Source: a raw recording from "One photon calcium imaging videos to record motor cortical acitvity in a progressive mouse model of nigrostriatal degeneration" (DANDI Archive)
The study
MitoPark mice gradually lose their nigrostriatal dopamine neurons. The authors image primary motor cortex (M1) repeatedly, at several ages, in MitoPark and control mice during a reach-to-grasp task.

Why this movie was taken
It is one of many sessions collected to compare ages and genotypes, and was not chosen for what it shows. MitoPark mouse ncb2769, 20-week age point, freely moving; no reach times are given. Virally delivered CaMKII-GCaMP6f brightens when calcium rises as neurons fire; the cells are listed as layer 5 corticospinal neurons. A head-mounted one-photon microscope views M1 from the side through a prism lens. Left: fluorescence with out-of-focus glow; any blood vessels look dark. Right: same field, local dF/F minus its 25 px blur, which removes field-wide changes; zero is each pixel's 25th percentile in this clip, scale -0.7% (black) to +8.2% (white). Vessel edges can also show here through motion or width changes. Recorded at 20 Hz; 7 raw frames averaged per frame (about 0.35 s), so faster events are blurred. The clip covers 0 to 59.45 s of a much longer session. No motion or bleaching correction was applied. Spatial scale not recorded; the view may be rotated or mirrored.

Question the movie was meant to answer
What activity do M1 neurons show at this age in this model, and where and when in the field does it occur?

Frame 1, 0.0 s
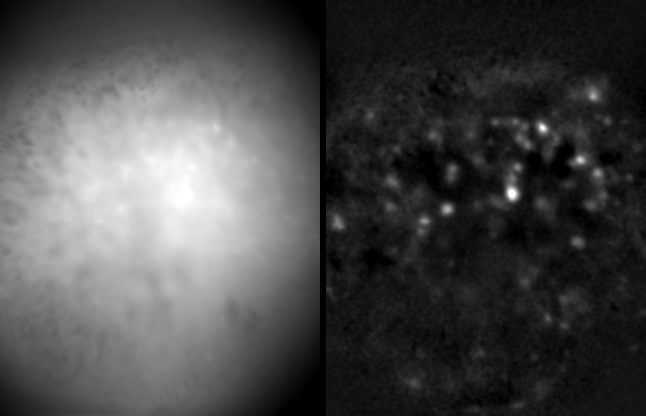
Pyramidal neurons of primary motor cortex are being filmed here through the calcium their firing lets in. Layer 5 corticospinal cells send axons to the spinal cord and help shape reaching and grasping. Spikes open voltage-gated calcium channels, and GCaMP6f brightens within tens to hundreds of milliseconds, then fades as calcium is pumped out. These cells integrate cortical and thalamic input, the latter partly under basal ganglia control. In MitoPark mice, mitochondrial failure slowly kills midbrain dopamine neurons, and in other work motor deficits are usually evident by 20 weeks. The recording asks what firing pattern M1 shows in that state; one animal without a control cannot isolate the effect of dopamine loss.

At the start, activity is sparse and uneven. One neuron near the middle of the field has the strongest calcium elevation and stands out even against the raw glow; a second strong cell lies nearby, and a dozen or more weaker, soma-sized spots are scattered around them. Most lie in a broad central band, with fewer, fainter ones beyond it, though uneven focus or expression could contribute. The short chains of spots are probably neighbouring cells, or a cell with its dendrite. A single frame cannot show whether these signals are rising or decaying, and the mouse's behaviour is unknown.

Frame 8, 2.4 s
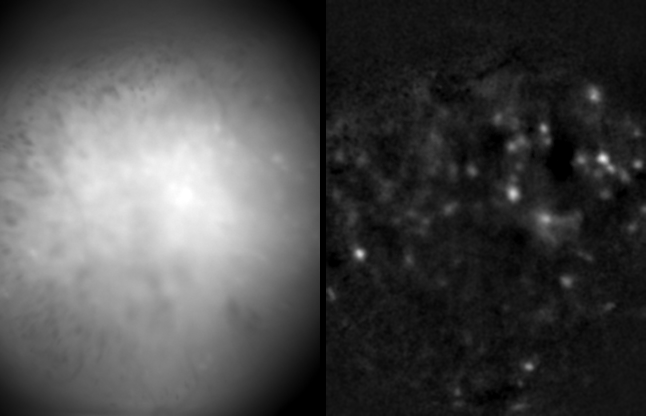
The active set of neurons is turning over cell by cell rather than rising and falling together. The central neuron and its upper neighbours, left unresolved at the start, are now fading, as are several cells on one flank. The central cell dims only gradually and is still elevated after 2.4 s; GCaMP6f usually decays faster after brief firing, so this cell is probably still spiking at a lower rate, although clearance after a strong burst could contribute.

Other neurons are recruited at different times. One lower-flank cell brightens by 0.7 s, peaks around 1.4 s and fades, while from about 1.7–2.1 s new cells light up at both flanks and deep in the opposite part of the field from the first cluster. Near the central cell, a compact spot grows with a hazy, branching extension, probably a soma with dendrites or overlapping out-of-focus processes. Persistent cells hold their positions, so movement alone is unlikely to explain this staggered activity. Its relation to behaviour remains unknown.

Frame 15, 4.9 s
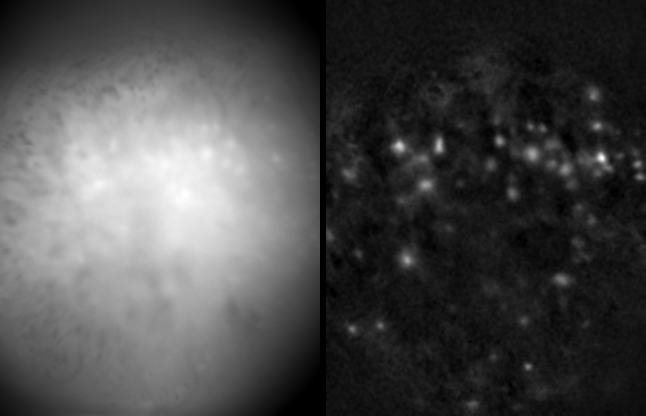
The network moves from scattered turnover to a more clustered recruitment, with separate groups of neurons becoming active within about the same second. Until about 3.5 s earlier activity mostly winds down: the central neuron keeps fading, the bright flank cell dims, and the hazy branching signal has halved by 3.1 s and is gone by about 4.2 s, fitting a short event. Then a group on the flank opposite the persistent cluster builds from about 3.5 s to 4.9 s, and cells between the central neuron and that cluster brighten mainly after 4.2 s, some visible even in raw fluorescence.

The climb over successive frames suggests repeated spiking that outpaces calcium clearance. The lower-flank cell that flashed at 1.4 s starts a second, stronger bout slightly earlier, from about 3.8 s, and is still climbing at 4.9 s. Shared cortical or thalamic drive could recruit such separated cells together, perhaps around a movement, but chance overlap of independently firing cells could look the same. A patch of below-baseline signal also gives way to active cells, probably ending a quieter spell, although background subtraction could exaggerate it.

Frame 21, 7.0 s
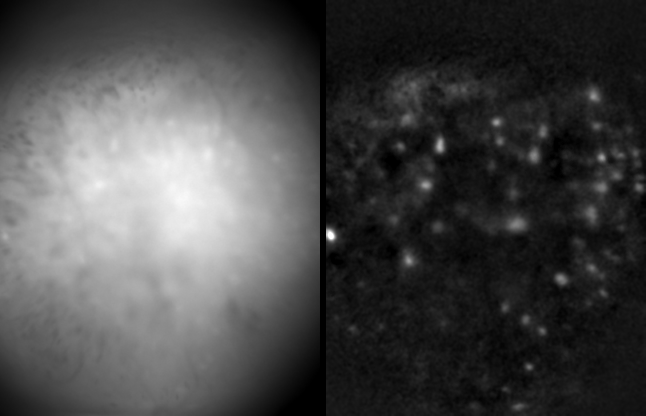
The coordinated recruitment breaks up, and its two groups separate in time. The cells between the central neuron and the persistent flank cluster peak around 4.9–5.2 s and mostly fade within about a second, consistent with calcium clearance after firing drops. The opposite flank lasts longer: its brightest cell climbs until about 5.6–5.9 s before declining. Shared input may have started both groups, but their firing did not end together.

Other neurons take over. A cell at the field's edge turns on from about 5.6 s and becomes the strongest signal, visible even in raw fluorescence, while a few deeper cells brighten from about 6 s. A hazy central source rises by 5.9 s, dims, then rises again at 7.0 s, as does one cell of the faded group, suggesting separate firing bouts. Several neurons stay elevated throughout, probably through repeated spiking. The late diffuse patch near the upper margin could be out-of-focus neuropil or tissue motion.

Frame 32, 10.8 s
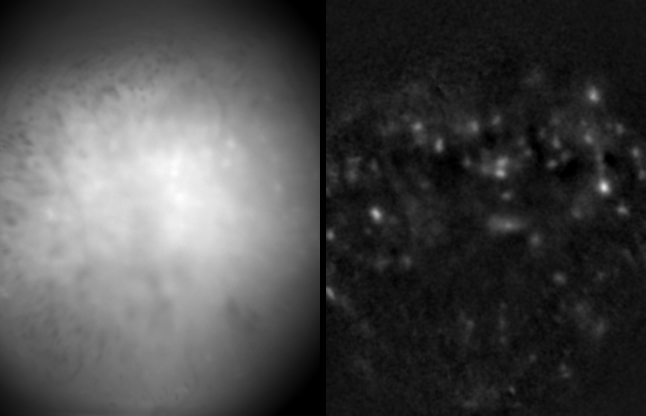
The network swaps one active set for another, with a quieter stretch around 8.4–9.1 s between them. The edge cell that dominated has lost at least 40% of its signal by 9.1 s and keeps fading to 10.8 s, so its firing probably tapers rather than stops at once; most deep cells fade too. An elongated neuron in the upper band peaks at about 7.7 s but declines over roughly three seconds, slower than GCaMP6f usually clears, so it probably keeps spiking at a falling rate. Beside the hazy central source a second lobe brightens after the first, which suggests two neighbouring out-of-focus cells, though a soma with its process remains possible.

Recruitment then restarts in stages: a compact group above that source and cells toward the persistent flank from about 9.1 s, a cell on the opposite flank peaking near 10.1 s, and a strong persistent-flank cell by 10.8 s. This stagger fits changing inputs to different cells better than one shared burst. The diffuse upper patch swells until 7.7 s and largely fades by 9.1 s, compatible with neuropil calcium, but motion is not excluded.

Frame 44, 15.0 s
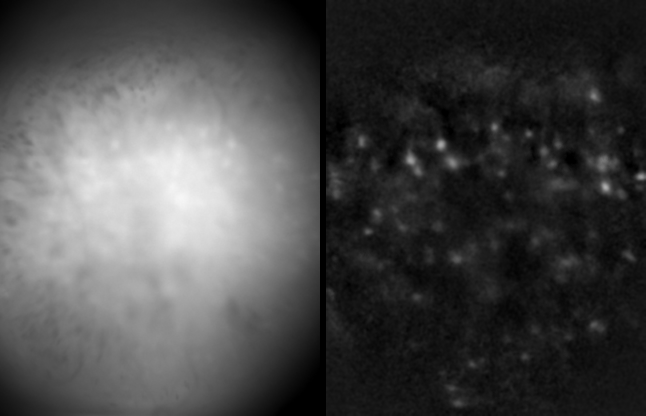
Activity moves between groups again, this time without an obvious quiet gap. The strong persistent-flank neuron peaks around 12.2–12.9 s, then dims but stays elevated at 15.0 s, probably because spiking slows rather than stops. A faint thread running from it toward a neighbour until 12.2 s could be a calcium-filled dendrite, though the adjacent dark patch makes a vessel edge possible. An upper-band neuron has its own bout, peaking near 11.9 s.

The compact central group fades gradually from about 11.5 s and is nearly gone by 15.0 s. The hazy source below it also declines, while a cell beside it rises separately, peaking around 12.2–12.9 s, which favours separate neighbouring neurons there. A cell at the field's edge turns on from about 12 s, before the flank neuron has peaked, and lasts to about 14.3 s; a few deeper cells brighten weakly around 13.3–14.0 s. Several upper-band cells toward the opposite flank then light up by 14.3–15.0 s. Their near-simultaneous onset may reflect shared input, but its source and any link to movement are unknown.

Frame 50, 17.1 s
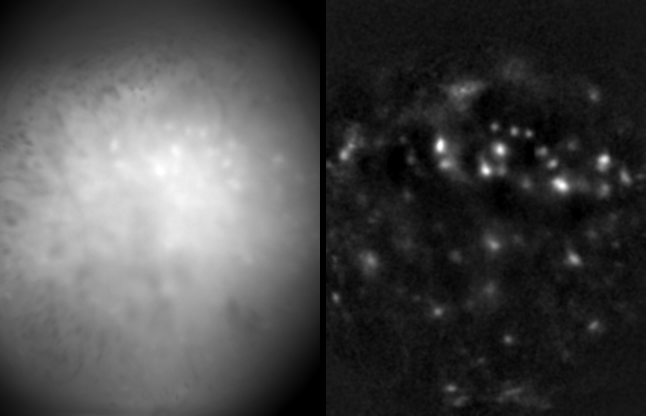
The upper-band neurons enter a strong bout, followed by later recruitment deeper in the field. A hazy rise among the central cells at 15.4 s resolves by 16.1 s into a bright neuron that peaks around 16.4 s, while its lower neighbour is still climbing at 17.1 s. An elongated cell toward the persistent flank rises over the same second and stays high. Several cells show in raw fluorescence. The continued climb and plateau suggest sustained spiking. The close onsets could come from common input, although independently timed bouts would sometimes overlap this closely; the early haze may be neuropil or out-of-focus calcium.

Cells toward the opposite flank that lit up together by 15.0 s now diverge: one fades, another strengthens from 16.4 s, and its neighbour dims, then recovers. Their shared onset did not lock them into one firing pattern. Deeper cells brighten mainly at 16.8–17.1 s, so the bout is staggered. The upper diffuse patch returns at 15.7 s, perhaps neuropil activity, though motion remains possible. Dark surrounds partly reflect background subtraction, so they are not evidence of inhibition.

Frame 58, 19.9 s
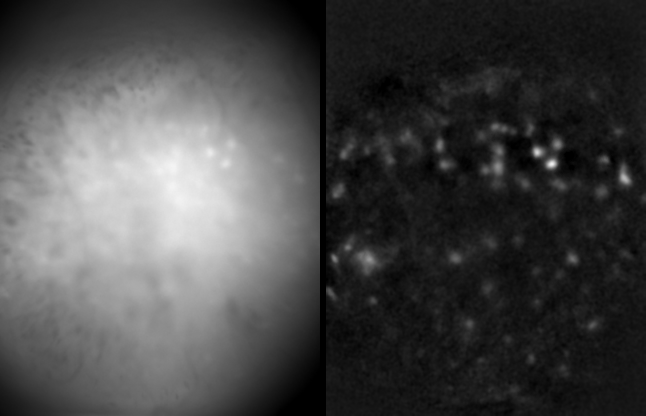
The bout is widest near 17.5 s, then winds down cell by cell while a small local ensemble takes over. The central pair fades gradually, and the strong elongated cell below the new ensemble falls at a similar pace, losing about a third of its signal from 17.5 to 18.2 s and most of it by 19.9 s, which fits tapering spiking or clearance. Of the two stacked neurons on the other side of the central pair, the upper fades first while the lower holds until about 18.9 s, so these neighbours stop separately. Most deep cells also weaken.

Beside the elongated cell, one neuron brightens by 17.5 s; a second, already active at 16.1 s, re-fires by 18.2 s; and a third joins by 19.6 s. At 19.9 s the three form the strongest group and show in raw fluorescence. Nearby cells sharing input could each reach threshold at their own time, but separate drives are also possible. A hazy source brightens between the fading central cells, probably another neuron or dendrite. Diffuse patches at the upper and deep margins, which rose with the bout, fade with it over about a second while cell positions hold, so shared neuropil or dendritic calcium fits better than sideways tissue motion.

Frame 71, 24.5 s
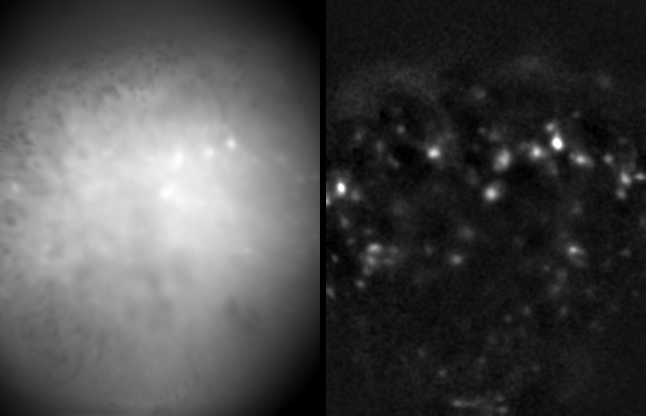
The three-cell ensemble stays active, but its members separate: the lower neuron dims from 20.6 s and is nearly gone by 24.5 s, its side neighbour peaks around 22.0–22.4 s, and the upper one dips slightly, then becomes the strongest by 23.8–24.5 s. Shared input may have recruited them, but each seems to follow its own drive. Two neurons at the persistent-flank edge have a strong bout of their own, one peaking near 21.0 s and the other near 21.7 s.

The hazy central source flares at 20.6–21.3 s and fades over about two seconds, fitting one bout that tapers. From 23.1 s a neuron just below it rises from haze to a compact soma, and one beside it strengthens by 24.5 s; both show in raw fluorescence. Toward the opposite flank, one cell comes and goes around 22.0 s, while diffuse signal precedes a sharp neuron at 23.8 s, perhaps local neuropil input followed by firing. An edge cell there dims, then returns strongly, suggesting a second bout.

The deeper hazy patch resolves into several spots, probably clustered neurons. The streaks at the deepest margin do not track image movement, so they may be out-of-focus or distorted processes.

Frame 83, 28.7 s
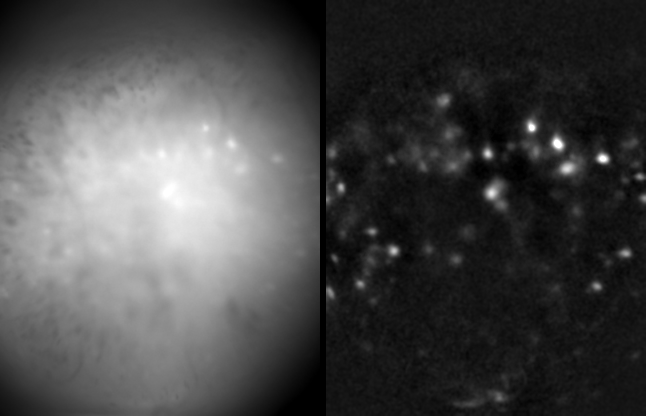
One neuron now anchors the active ensemble while the cells around it change. The ensemble's upper member is strongest from about 25.5 to 27.3 s, when it exceeds the display range, and a thin process runs from its soma toward the upper margin. This is probably its apical dendrite filling with calcium during sustained spiking. The cell then dims but stays strongly elevated at 28.7 s, as its side neighbour weakens.

Other neurons join separately. One beside the ensemble climbs from about 25.2 s, another toward the persistent flank rises from about 25.9 s, and a small central cell emerges at 27.3 s. A further ensemble neighbour strengthens mainly at 28.3–28.7 s. The compact central neuron dims until 28.0 s, then rises again with adjoining lobes, suggesting a second bout alongside neighbouring cells or dendrites.

On the opposite flank, the sharp cell and the edge cell fade. Nearby haze breaks into several weak spots by 28.0 s, favouring clustered out-of-focus neurons over neuropil alone.

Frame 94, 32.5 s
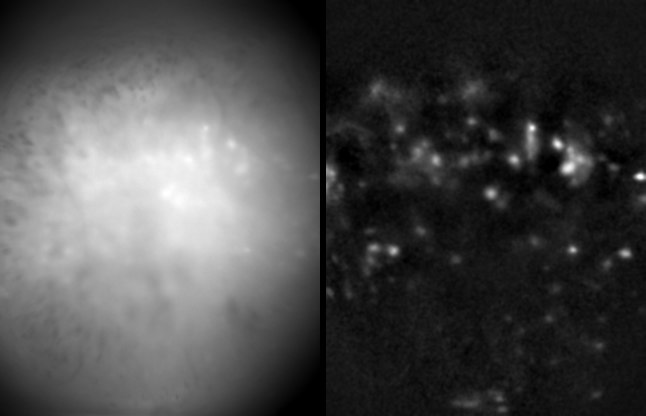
The strong ensemble is handing over to a wider, weaker recruitment of the upper band. Its uppermost neuron fades gradually from 28.7 s, while the one beside it stays bright until about 31.5 s before dimming. The lower neuron dips near 30.1 s, then strengthens to about 31.8 s, consistent with a second bout. Haze spreading beside it from 30.1 s becomes patchy, probably from neighbouring somata or dendrites. The compact central neuron peaks around 29.4 s and declines over three seconds, suggesting tapering spiking rather than an abrupt stop.

At 31.8–32.5 s, many small spots light up between the central cells and the opposite flank, where a hazy source separates into several. Their close timing may reflect shared input. A straight process also brightens below the uppermost soma and shows in raw fluorescence. The soma is still bright but stays level while the process more than triples, so the process probably belongs to a deeper neuron whose apical dendrite passes there, although a descending process of the upper cell remains possible. Diffuse upper patches return too, so neuropil activity or motion may contribute.

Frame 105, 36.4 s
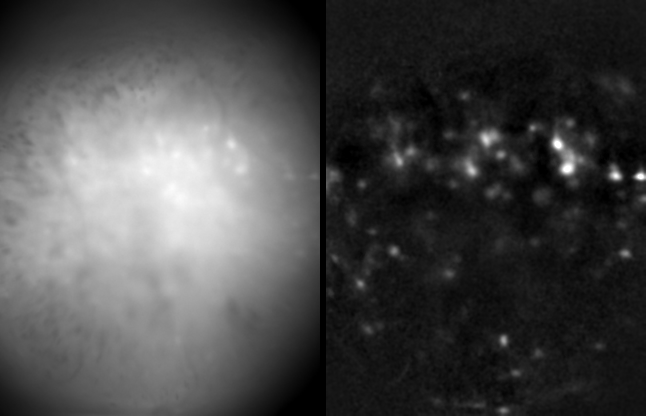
The broad recruitment first widens, reaching its greatest extent so far at about 33.6 s, then gives way to stronger firing in fewer cells. Many upper-band neurons fade through a dip at 35.7 s, but by 36.4 s several central and opposite-flank sources stand out as bright, compact somata. A pair of central cells builds from about 35.0 s, suggesting accumulating spikes, while others brighten mainly from 35.7 s. Shared input is plausible, though a small focus shift could add to the sharpening.

The persistent-flank ensemble remains active; an additional lower member joins by 33.9 s, and after a dip at 35.7 s two cells brighten again, probably in renewed bouts. The straight process fades faster than the spot at its top, so the two may be separate cells. The compact central neuron dims as its neighbour emerges, indicating two cells. A lower opposite-flank cluster peaks around 33.9–34.3 s and subsides, while a deep neuron brightens from about 36.0 s. One upper hazy patch condenses into a soma-sized spot at 33.9 s, so at least part of that signal is probably neuronal rather than motion.

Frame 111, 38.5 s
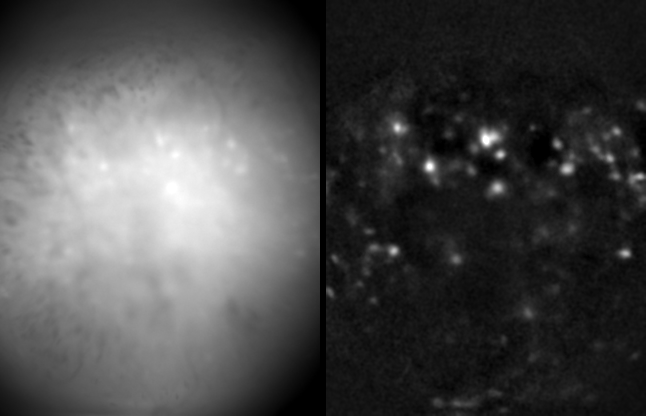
Firing shifts from the persistent-flank ensemble toward central and opposite-flank neurons. The ensemble's upper cell fades from about 37.1 s to less than half by 38.5 s and its lower partner mainly after 37.4 s; both remain elevated, suggesting tapering spiking rather than an abrupt stop. Meanwhile the central pair strengthens, and an opposite-flank neuron climbs from weak signal at 36.7 s to a strong plateau by about 37.8 s, probably through sustained spiking. Another cell above it builds from about 37.1 s. These opposite trends weaken the earlier idea that a focus shift drove the sharpening.

A compact central soma emerges from haze over about two seconds and shows in raw fluorescence by 38.5 s. It lies nearly a soma's width from the compact central neuron active earlier, so this is probably a different neighbour being recruited; one nearby cell fades. Toward the persistent-flank edge, the two strong cells weaken as a chain of small spots appears, perhaps neighbouring somata or a dendrite. The dark patch beside the ensemble persists as its neighbours dim, and the raw fluorescence there is also lower, so subtraction alone explains it poorly; reduced local activity or a vessel change is possible.

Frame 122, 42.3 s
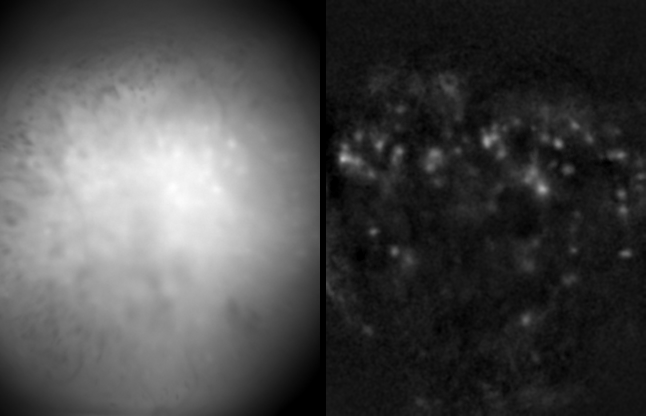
The central and opposite-flank bout winds down, and different neurons take over. The main opposite-flank neuron and the compact central cell fade from about 39.2 s over one to two seconds. The central pair stays strong until 40.9 s and then drops, so firing stops at different times across the group. Meanwhile, the persistent-flank ensemble briefly regains activity: its lower cell peaks around 39.2 s and an upper one near 40.6 s, while a deep neuron flares only around 39.2 s.

At 41.6 s, haze spreads between the central cells and that ensemble. By 42.3 s it contains a bright soma-sized spot with an upward extension, probably a neuron and its dendrite or a neighbouring cell, and the spot shows in raw fluorescence. Cells at the opposite-flank edge brighten together, suggesting shared input. A dark line and fine texture at 41.6 s point to brief tissue motion, so a focus shift may contribute, although several cells keep their positions. The brighter raw central glow would also fit broader neuropil activity.

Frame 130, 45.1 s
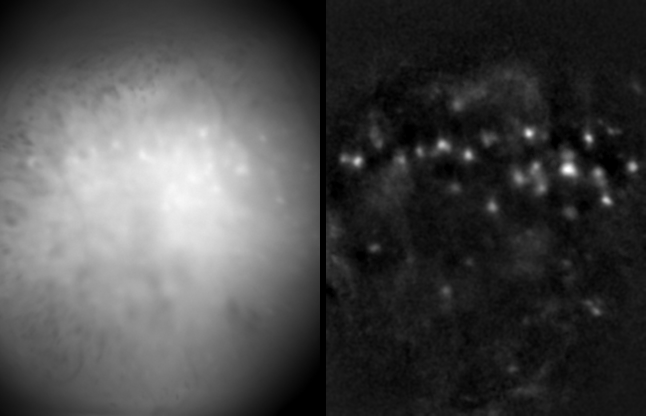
M1 moves into another broad bout, after the previous active cells taper off. The soma-sized spot that emerged from haze peaks around 42.7–43.4 s and then fades. The source above it keeps rising slowly and is the brighter of the two by about 44.8 s, so these are probably two neighbouring neurons, which weakens the soma-and-dendrite reading. The hazy central cells toward the opposite flank dim over the same period, and a deep cell fades as well.

Two persistent-flank neurons lead the new recruitment, rising from about 43.0 s and strong by 43.7–44.1 s, and a neuron near the opposite-flank edge strengthens just as early, from 43.7 s. Between 44.1 and 44.8 s, a row of upper-band neurons brightens nearly together, along with a persistent-flank cell that becomes the strongest by 45.1 s. Several show in raw fluorescence. Shared cortical or thalamic input could drive this, perhaps around a movement, though a chance overlap is not excluded. The leading cells hold position, which argues against lateral motion, though a focus shift remains possible. Diffuse signal spreads above the row, perhaps from apical dendrites or neuropil.

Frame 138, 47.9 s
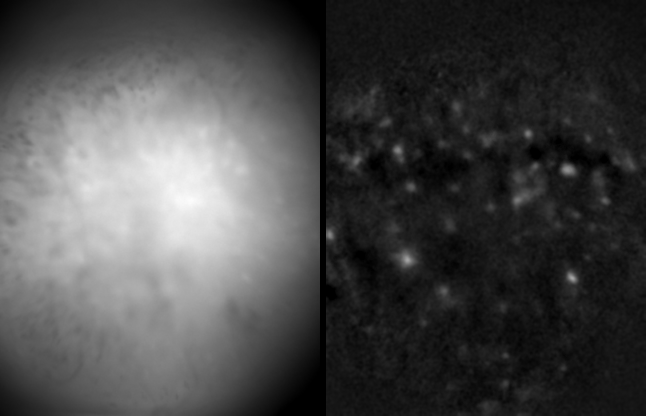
The broad bout ends within about two seconds, and firing moves from the upper-band row to a few deeper neurons. Most of the row is past its peak by 45.5 s and fades over the next second, which fits loss of drive followed by calcium clearance. The strongest persistent-flank neuron outlasts it, dimming gradually but still elevated at 47.9 s, so its spiking probably tapers. A cell below it flares around 46.2–46.5 s and is largely gone by 47.9 s.

Among the deeper cells, one on the opposite-flank side peaks briefly near 46.9 s, as does the edge cell that dominated near 7 s, while two widely separated neurons, first evident around 46.2–46.5 s, strengthen to 47.6–47.9 s. One of these is the lower-flank cell already active at 1.4 and 5.9 s, so it fires in separate bouts. This staggered rise suggests new input to different cells, though fine texture at 46.5 and 47.6 s indicates brief motion. The diffuse upper signal has largely faded by 46.2 s, before that texture appears, which modestly favours dendritic or neuropil calcium. The central cluster becomes a slanted streak, perhaps from overlapping dendrites or a slight focus change.

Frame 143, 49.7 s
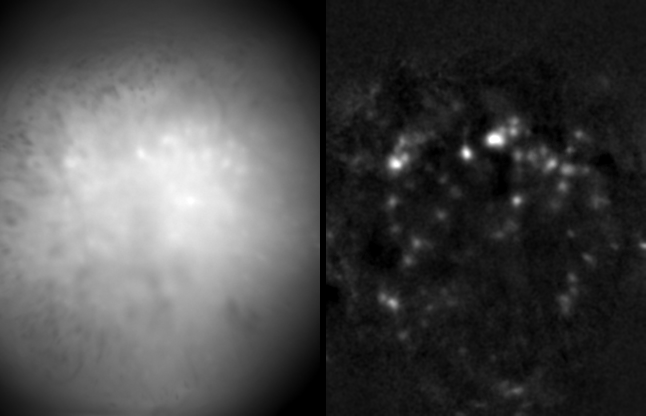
M1 enters another broad bout out of a lull near 48.3 s, about as quiet as the one at 9.1 s, and the upper band again takes part most strongly. Neurons in the centre and on both flanks begin to brighten together around 48.6 s, which could reflect shared input or a chance overlap. They then diverge: two central cells and one opposite-flank cell climb to 49.3–49.7 s and show in raw fluorescence, while a cell just below that flank neuron peaks near 49.0 s and fades. The longer climbs fit repeated spiking that outpaces calcium clearance.

The two deep neurons that were strengthening now fade, the opposite-flank one steadily from 48.3 s, as a different deep pair on that side emerges from 49.0 s. The central slanted streak gives way to a compact soma by 48.6 s, which a slight focus shift could explain, though the continued, unequal rises elsewhere favour real activity. A faint thread above one bright central cell is probably its apical dendrite. The haze above the central group precedes its peak and then weakens, perhaps early dendritic or neuropil input.

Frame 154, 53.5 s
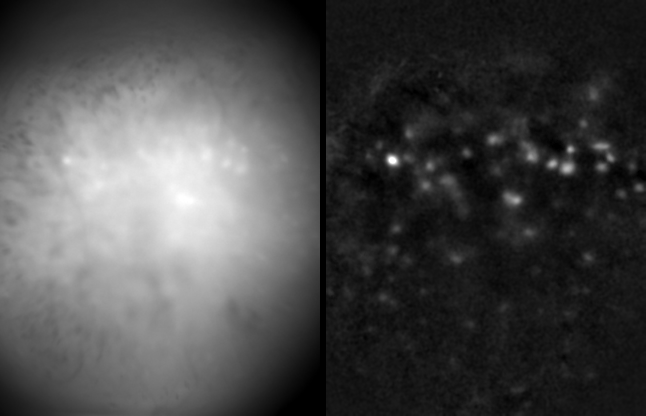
The broad bout holds until about 51.4 s, then collapses within about a second, and firing narrows to a few upper-band neurons. The brightest central cell exceeds the display range until about 50.4 s and then drops, while its neighbour with the thin process fades gradually from 49.7 s. The main opposite-flank neuron strengthens to about 50.4–51.1 s and stays the strongest signal through 53.5 s; GCaMP6f would normally clear within that time, so this cell is probably still spiking.

Recruitment continues in smaller groups. A diagonal chain between that neuron and the central cells lights up together by 50.4–51.1 s, and a cell below the flank flares at 51.1–51.4 s; both then fade, fitting short bouts. The deep opposite-flank pair also fades. Persistent-flank neurons hold or regain activity, and the edge cells there flicker at 51.1–51.4 s, then brighten again by 53.5 s, so activity shifts toward that side, perhaps through new input. The lower central neuron re-fires around 51.1–51.8 s, then gains a second lobe, probably a neighbour. A hazy streak below the fading chain at 53.5 s could be a dendrite, or a slight focus shift.

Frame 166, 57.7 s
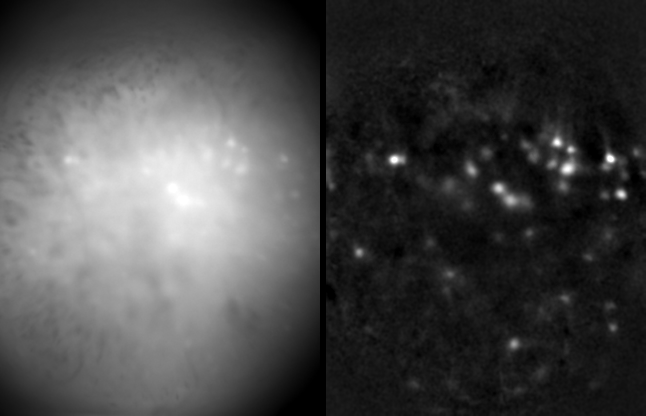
Firing moves toward the persistent flank, then spreads back to the centre while several earlier cells stay active. Two neurons at that flank's edge strengthen by 54.2–54.9 s and remain bright to 57.7 s. The paired ensemble neurons inside them climb until 55.6 s, but only one holds after 56.3 s. The main opposite-flank neuron also stays elevated, so all these lasting signals probably reflect continued spiking.

The lower central neuron nearly fades by 55.6 s, then its site lights up again by 57.0 s. The cell beside it takes another course, climbing steadily from about 54.5 s, so the bright pair they form by 57.0 s, visible in raw fluorescence, comes from separate onsets rather than one shared trigger. Cells above them peak in turn, near 56.0 and 57.0 s, while two separated deep neurons emerge mainly at 57.0–57.7 s.

An upper ensemble cell re-emerges from about 55.6 s and strengthens through 57.0 s where a dark patch lay at 54.2 s, which favours a quiet spell in a frequently active neuron over a vessel there. Parallel threads rise from it and an edge cell, probably apical dendrites heading toward the pia.

